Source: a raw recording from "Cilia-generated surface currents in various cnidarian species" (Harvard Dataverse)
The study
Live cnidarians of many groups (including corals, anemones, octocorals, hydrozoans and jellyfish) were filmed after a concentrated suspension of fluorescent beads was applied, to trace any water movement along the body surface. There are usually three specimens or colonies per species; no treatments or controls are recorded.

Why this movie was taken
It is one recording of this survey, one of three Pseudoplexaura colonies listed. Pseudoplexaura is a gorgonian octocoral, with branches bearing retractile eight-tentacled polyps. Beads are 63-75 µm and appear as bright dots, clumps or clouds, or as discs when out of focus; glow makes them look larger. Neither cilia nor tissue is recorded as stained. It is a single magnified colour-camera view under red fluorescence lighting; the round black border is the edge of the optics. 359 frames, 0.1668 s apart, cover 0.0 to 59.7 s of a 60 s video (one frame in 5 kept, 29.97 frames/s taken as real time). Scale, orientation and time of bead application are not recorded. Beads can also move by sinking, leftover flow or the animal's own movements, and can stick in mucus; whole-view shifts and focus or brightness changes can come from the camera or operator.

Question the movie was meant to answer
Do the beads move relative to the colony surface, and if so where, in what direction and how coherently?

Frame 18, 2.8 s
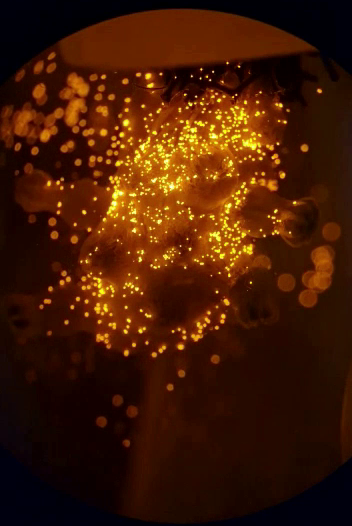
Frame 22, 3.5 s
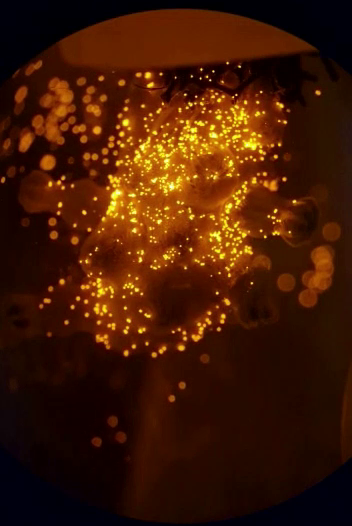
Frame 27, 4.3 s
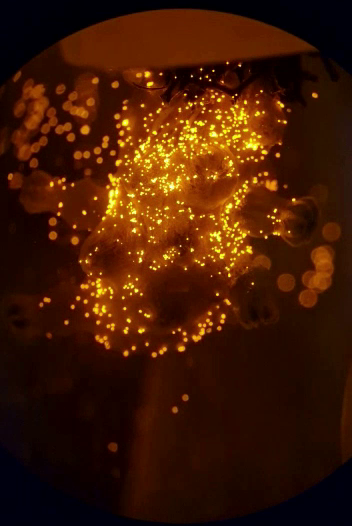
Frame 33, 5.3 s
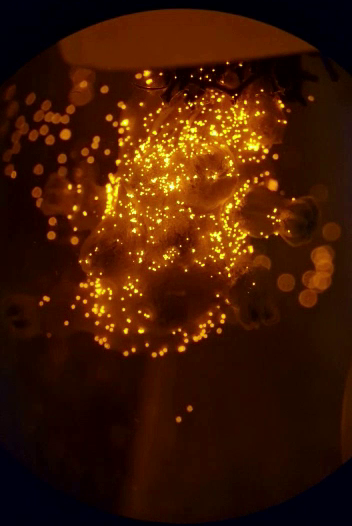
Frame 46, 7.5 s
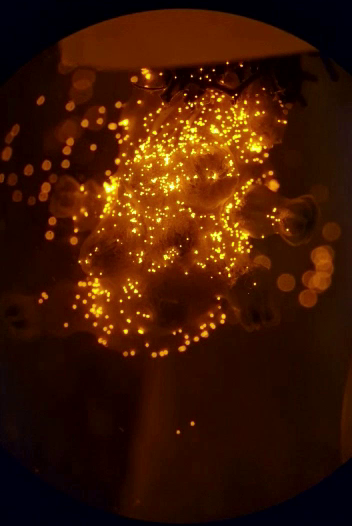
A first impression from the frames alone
Beads converge into a strip and travel along the seam into one clump. Seen: beads from the nearby coenenchyme move into a thickening strip from about 2.8 s, before the strong contraction at 5.0 s. They then shift along the strip toward the mount into a compact clump, which separates from the rest by about 9.3 s and breaks up after about 10 s. In the view this runs opposite to the downward part of the open-water drift beside it. Inference: the turn from spreading outward to travelling along a seam suggests a groove, mucus strand or ciliary tract. Tightening of the fold by polyp contraction may add to it. The path is a better test of active transport than the simple outward creep because its direction is specific.

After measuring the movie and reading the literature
Beads slide along a polyp's base, then fall
On one sea-fan branch, tracer beads slid to the base of one polyp, followed the crease to an open corner and left there; sinking down the branch's curved side explains this best, but the crease's slope could not be measured.

Pseudoplexaura is a sea fan whose polyps stand out from a common tissue covering the branch. Beads were dropped on it to see whether its surface moves water. The first reader saw beads gather at one polyp's base and run along the crease into a clump, and asked whether this was active transport.

What cannot be tested should come first. The crease's slope and the direction of gravity are not recorded, and there is no dead or inverted branch. The cause is therefore inferred.

The movement is real, in one seam of one colony. Signal in the crease climbs from the first seconds to a maximum near 6.7 s, starting before the polyp contracts at 5.0 s. Beads come left off the common tissue, reach the polyp base, turn, and run toward the mount. Of the seam tracks that move, 12 of 13 early and 15 of 15 later go this way, at 0.7-1 px/s; about half stay still. Since the run goes on long after the contraction, with tissue beside the seam nearly fixed, the contraction did not drive it, though it may have packed the clump.

Two details change the meaning. First, on this colony 152 of 157 mobile tracks go outward from the branch's middle (139-153 depending on the centre chosen), while most coenenchyme beads do not move (161 of 202). Grains on a rounded surface would do that, with the polyp base as a wall that steers them. Second, the clump does not disperse in place: it blurs at the notch, and a blurred clump, apparently the same one, passes behind the polyp and drifts away. It is then farther from the camera.

The Methods give dense beads (1.09 g/cm3), sinking below 1 cm/min, under 1-2 cm of water and a stereomicroscope. A top-down view is likely, so going 'up' the image need not oppose gravity. The same paper reports no surface current and no extending surface cilia in Pseudoplexaura, against a ciliary tract.

The evidence is not all one way. Bead blur, my depth test inside the crease, grows when pooled but not in individuals: 2 of 4 broaden and 2 narrow. Neither other colony shows the full sequence: in #2 beads line up and creep; in #1 they hardly move. Those excerpts start later.

I favour passive, gravity-driven shedding steered by a polyp-base crease, about 70%, with leftover water flow the main rival. The reader's 'groove' is supported as a path; 'ciliary tract' is not. Passive shedding is known in stony corals. What remains new is one small route on one branch.

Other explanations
(a) Residual or sinking-plume water flow pushes the beads. FOR: free beads beside the polyp go left at about 5.7 px/s, and beads leave colony #2 on both sides; it too could give an outward fan. AGAINST: that drift has no net mountward part early (mean dy -0.1 px) while the seam run is mountward and keeps a similar speed late. About 18% as main cause; likely a contributor. Not testable without a flow-free control.
(b) Polyp contraction drags or squeezes beads. FOR: the clump forms at 6-9 s, after the 5.0 s contraction; one polyp bead moves about 7 px the same way. AGAINST: the strip forms before it; another polyp bead moves about 3 px the other way; coenenchyme bead (115,225) stays within about 1.5 px; 15 of 15 moving seam tracks go on mountward at frames 62-359. About 4%; may have compacted the clump.
(c) Ciliary tract. FOR: steady, direction-specific path. AGAINST: the paper finds no surface cilia or currents in Pseudoplexaura; no common seam run in 2 other colonies; about half the beads in the same seam stay still. About 4%. This crease was not stained.
(d) Mucus strand sliding off. FOR: beads clump and leave together. AGAINST: no strand visible, beads also travel singly; mucus unstained. About 4% as driver.
(e) Camera, focus or excerpt artefact: excluded for colony #3's motion, which is relative to fixed beads in the same frames. No averaging or projection was applied. The one-in-five frame sampling could cause link swaps in the dense strip but not the sparse late tracks.

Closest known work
Nearest: PMC13111671 (opened): same species and dataset; reports no surface current and no surface cilia. Left as new: only the path of passive beads at one polyp base in one colony. PMC8795188 (opened, passages): branching stony coral Stylophora sheds particles passively by gravity and water motion; same principle, different animal, no seam path. PMC5457406 (opened, passages): mucus-entangled sediment on stony corals moves down inclined planes to the edge and is shed, with ciliary movement; same downslope-to-edge outcome, but with cilia. PMC13319206 (abstract only): black corals have beating epidermal cilia; a contrast.

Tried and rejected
First outward count (94% of 232 tracks; 91% of 98; 69% of 35 late) included open-water beads in a box; replaced by a hand-drawn colony outline and five centres: 139-153/157, 54-57/60 and 17-21/22 for the three periods. The outline and centres were chosen by eye. Shuffle test (mean cosine 0.70 against 0.135) was on the old set. In the other colonies the looser box count gave outward 0.71 (#2, 126 tracks) and 0.90 (#1, 72 tracks), also mixing in open water.
Brightness centroid: saturated, not used for speed. Bead blur as a depth gauge: too few fits at first, then repeated with a smaller window: mixed; early fits gave too few beads at the seam end to use. Fall in mobile tracks with time was not used as evidence, as the supply of loose beads also falls. Link swaps are possible in the dense strip. Loops of beads left of the central polyp in colony #2 were seen but not pursued.

